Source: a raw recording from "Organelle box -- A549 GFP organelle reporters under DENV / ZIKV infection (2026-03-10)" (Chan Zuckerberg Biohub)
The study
Live A549 human lung adenocarcinoma cells, each well carrying one GFP-tagged organelle marker, were imaged in 3D every 6 h on a spinning-disk confocal, in two uninfected wells and in wells infected with dengue or Zika virus. The collection allows organelle markers and cell appearance to be compared across conditions over time.

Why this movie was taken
It is one field of an uninfected control well (B5), one of 29 control fields with this marker (wells A5 and B5); 16 dengue and 16 Zika fields share its layout and fixed contrast. It was not selected for what it shows. Left: GFP-tagged G3BP1, listed as a stress granule marker, as a maximum projection that may not span the whole cell depth (gamma 0.7; brightest parts can saturate). Right: label-free phase, one plane. Scale 0.353 µm per pixel. Only 4 frames, at 0, 6, 12 and 18 h after the first; no virus was added to this well. Cells can move, divide or detach unseen between frames. Bleaching, drift and focus are uncorrected, and fields of one well may overlap.

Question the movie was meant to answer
In uninfected cells, how is G3BP1-GFP distributed, and do its distribution or brightness, or the cells' number and shape, change over 18 h?

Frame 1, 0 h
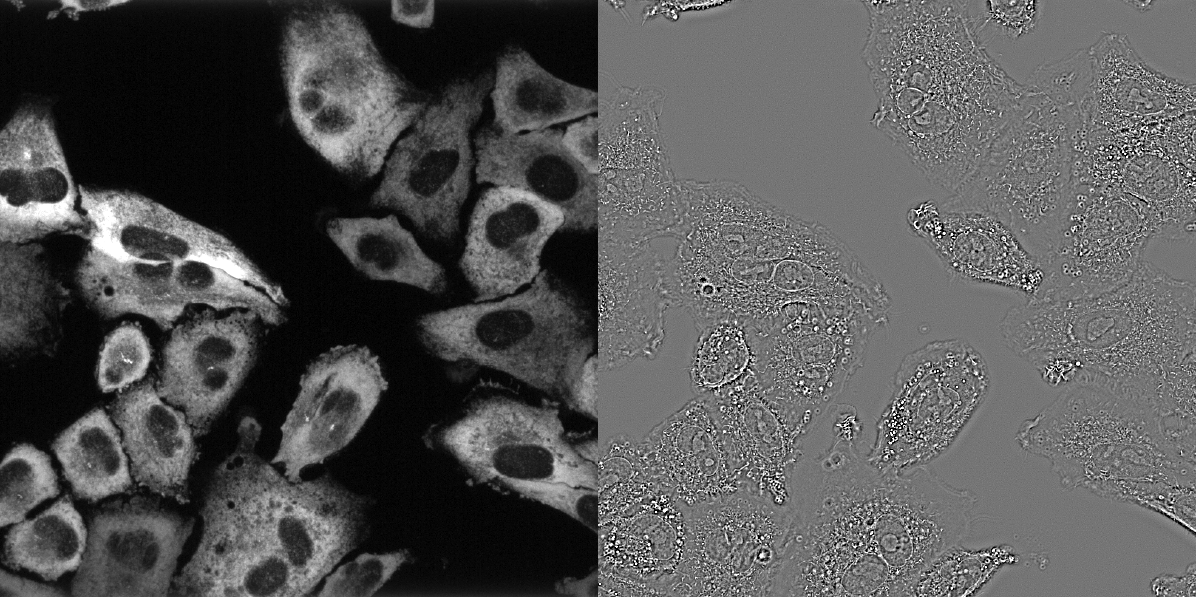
G3BP1 is an RNA-binding protein that normally stays dispersed in the cytoplasm. In other work, when stress stalls translation and releases mRNA from ribosomes, G3BP1 binds the exposed RNA and condenses with it into stress granules, usually many round foci per cell. These uninfected A549 cells, an adherent epithelial cancer line, provide the baseline for the dengue and Zika wells: does G3BP1 stay dispersed over 18 h, and do the cells stay attached and keep growing?

At this first time point the cells are largely in the unstressed state. G3BP1-GFP fills the cytoplasm and is mostly kept out of the nuclei, which appear as dark ovals, and out of small round vacuoles or droplets. A few cells hold small bright specks or short rods near the nucleus, clearest in a small compact cell. They are too few and too elongated for a typical stress-granule response, and are perhaps local aggregates or a perinuclear structure; this marker alone cannot identify them.

Signal differs between neighbours, probably through uneven expression and cell thickness; the brightest band lies where two cells abut or overlap. Several cells appear binucleate. The population is subconfluent, with spread, granule-rich cells beside smaller compact ones, leaving open space for migration and division.

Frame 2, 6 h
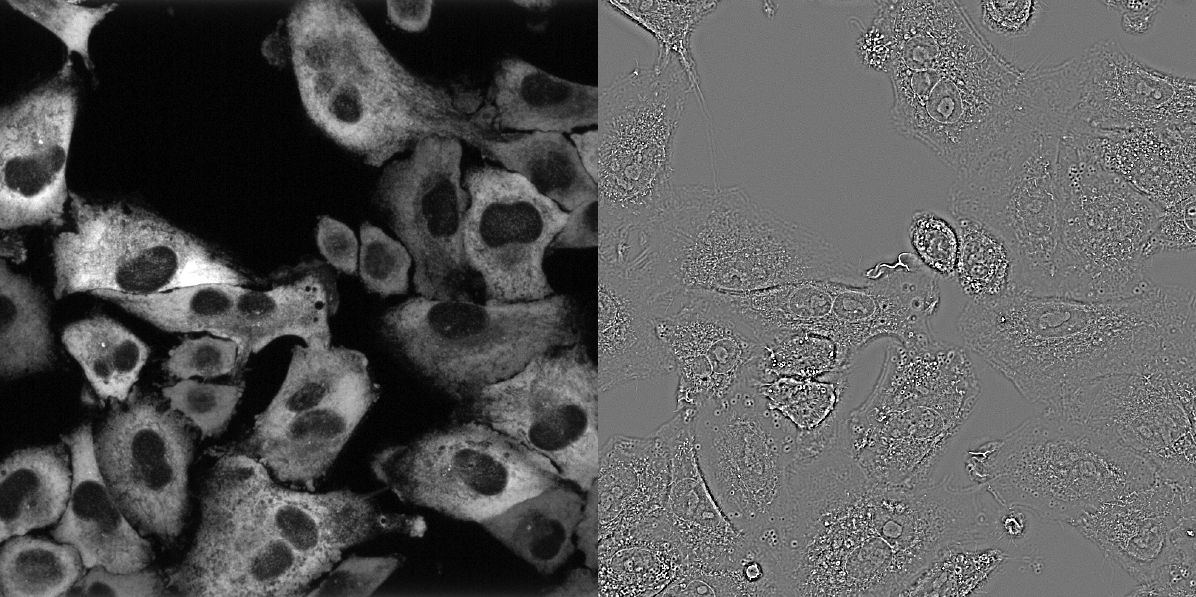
The uninfected cells keep G3BP1 dispersed while they migrate, spread and probably divide. G3BP1-GFP still fills the cytoplasm and is largely kept out of the nuclei, with no crops of round foci that would mark a stress-granule response. The rod in the small compact cell is now a small dot, if the speck-bearing cell that has spread nearby is the same one. This fits a local, remodelling structure rather than a stress response.

Two pairs of small, similarly bright cells now lie side by side. One sits where a single spindle-shaped cell was, so these are probably new daughters; the other pair's mother is unclear, and mitosis itself fell between frames.

The two abutting bright cells now meet along a sharp cleft. The lower, binucleate one has pushed a thin, ruffled edge into open space, and its vacuoles appear to have changed ends. The bright band has broadened within the upper cell, favouring redistributed cell thickness or overlap over G3BP1 condensation.

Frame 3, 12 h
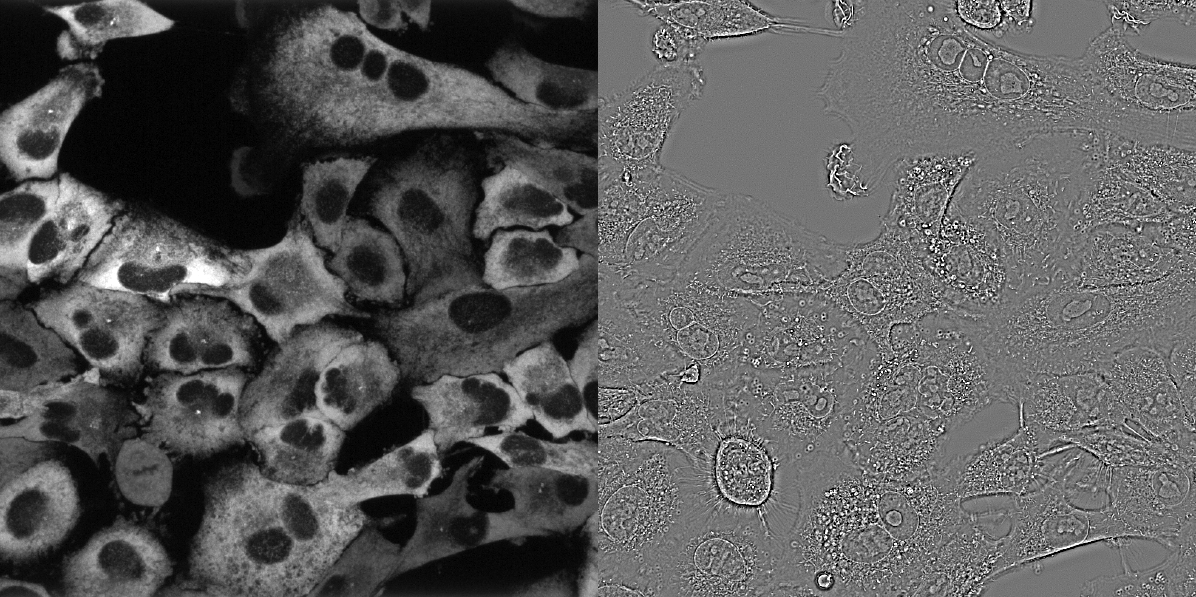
The uninfected population keeps proliferating, and this frame catches mitosis itself. A rounded cell, tethered by retraction fibres, holds a dark bar of aligned chromosomes, so it is in metaphase. With its nuclear envelope broken down, G3BP1-GFP fills the whole cell except the chromosomes, without forming granules.

Both pairs of small cells seen at 6 h have probably become spread neighbouring pairs. Their small, faintly outlined nuclei, then about 50 to 110 µm² in area, now cover about 145 to 175 µm² and are much darker, lobed in one pair and nearly oval in the other, as expected if G3BP1 exclusion is restored after nuclear reassembly. Near the edge of the group, two compact cells of matching brightness occupy the place of one broad cell with a large bilobed nucleus, probably another division, while growth, spreading and migration close many gaps. The large multinucleate cell extends a broad lamella into open space.

Several cells carry one or two bright specks beside the nucleus, often at its indentation. This suggests a centrosome- or Golgi-associated site, or a perinuclear aggregate, rather than stress granules; G3BP1 otherwise stays dispersed. In the brightest cell, signal now flanks a bent nucleus, again favouring cell thickness.

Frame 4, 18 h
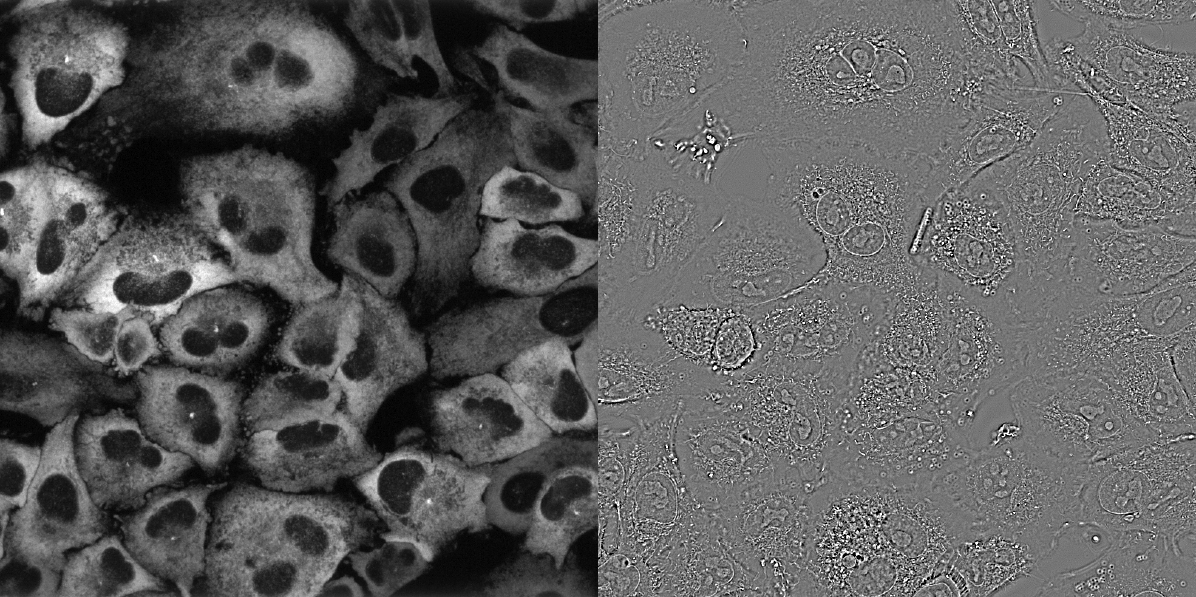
The uninfected cells have closed most of the open space by migrating, spreading and probably dividing, while G3BP1 stays dispersed. The large multinucleate cell has carried its nuclei about 40 µm into the gap, and a neighbour has spread in from below. This neighbour is probably the binucleate cell that abutted the bright cell earlier. Its two nuclei are not new: phase already outlined both at 12 h, when G3BP1 signal, probably from cytoplasm above or below, hid one of them.

Below the bright cell, two small cells, one still rounded, occupy the place of a cell that had one large and one small nucleus. They are probably its daughters: G3BP1 signal over their nuclei is roughly half that of the cytoplasm or more, against about a sixth in settled cells, and the proposed daughters at 6 h also showed weak exclusion. The metaphase cell is gone; two cells with dark, lobed nuclei now lie on either side of where its chromosome plate was and may be its daughters, but the division itself was not caught.

Specks persist in the bright cell's nuclear indentation and between the two nuclei of the cell below it. About ten cells now show one, so the position recurs, but whether it is centrosomal, Golgi-associated or an aggregate stays open. No cell shows the scattered round foci of a stress-granule response, so this control field keeps its baseline through 18 h.

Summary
G3BP1 is a cytoplasmic RNA-binding protein that condenses with released mRNA when stress stalls translation. In these uninfected A549 cells it stays dispersed at 0, 6, 12 and 18 h, largely kept out of nuclei and vacuoles, while the population grows. At 0 h spread and compact cells leave wide gaps. By 6 h two small paired cells sit where one spindle-shaped cell was, probably new daughters. At 12 h a rounded metaphase cell shows G3BP1 spreading through the whole cell except the chromosomes once the nuclear envelope is gone, without granules, and two compact cells have replaced one broad cell with a large bilobed nucleus. By 18 h migration, spreading and probably further divisions have filled most gaps, raising cell cover from about half of the field to three quarters; a multinucleate cell has extended a lamella and carried its nuclei about 40 µm after it. G3BP1 signal within the brightest cell moves from a band at its border to both sides of a bent nucleus, as expected if cell thickness or overlap shifts. Small perinuclear specks are present throughout and seen in more cells later.

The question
G3BP1-GFP is diffuse, cytoplasmic and mostly nucleus-excluded in all four frames, and no cell shows a stress-granule response; the movie answers this clearly for these time points. The marker can report one: in a dengue and a Zika field at the same contrast, some cells fill with dozens of round foci. Transient granules could be missed between frames, and the projection may omit some depth. Cell number rises, from roughly 25 to 30 at 0 h to about 40 at 18 h by eye including cut cells, but migration contributes as well as division. Cells become more crowded and many spread. Brightness is only partly answered: neighbours differ throughout, and the median signal over cells falls by about 14%, against changes of about -10% to +7% in three other control fields. Thinner spread cells, bleaching, focus or cells entering the field could each cause this, so it does not show loss of G3BP1. Those three fields, from both control wells, also keep G3BP1 dispersed with sparse specks, but a few fields cannot stand for all controls.

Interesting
1. Several cells carry one or two bright G3BP1 specks beside the nucleus, often in its indentation or between two nuclei, in about four cells at 0 h and about ten at 18 h, while cell number also rose. These could mark a centrosomal or Golgi-linked site, or an aggregate of the tagged protein. The position is clear; the identity is unknown. Co-stain for pericentrin, GM130, poly(A) RNA and endogenous G3BP1, and test whether cycloheximide, which inhibits stress granules in other work (PMC10824102), dissolves the specks.

2. Small, probably newly divided cells at 6 and 18 h exclude G3BP1 from their nuclei only weakly, and the 6 h pairs have dark nuclei by 12 h. G3BP1 trapped during nuclear reassembly may take time to leave, though cytoplasm above a small nucleus could look the same; in other work, chromosome clustering by Ki-67 at mitotic exit helps keep ribosomes and other cytoplasm out of the new nucleus (PMC8786303). Confidence is low to moderate. Image divisions every few minutes with a chromatin marker, in optical sections.

3. Multinucleate and lobed nuclei are common. One cell probably keeps two nuclei from 0 to 18 h as it migrates, although G3BP1 shows only one of them at 12 h, so dark ovals in this marker can undercount nuclei. One pair of probable daughters goes from small round nuclei at 6 h to lobed ones at 12 h, so lobing may arise soon after division. Track divisions with membrane and chromatin labels, and compare untagged A549 cells.

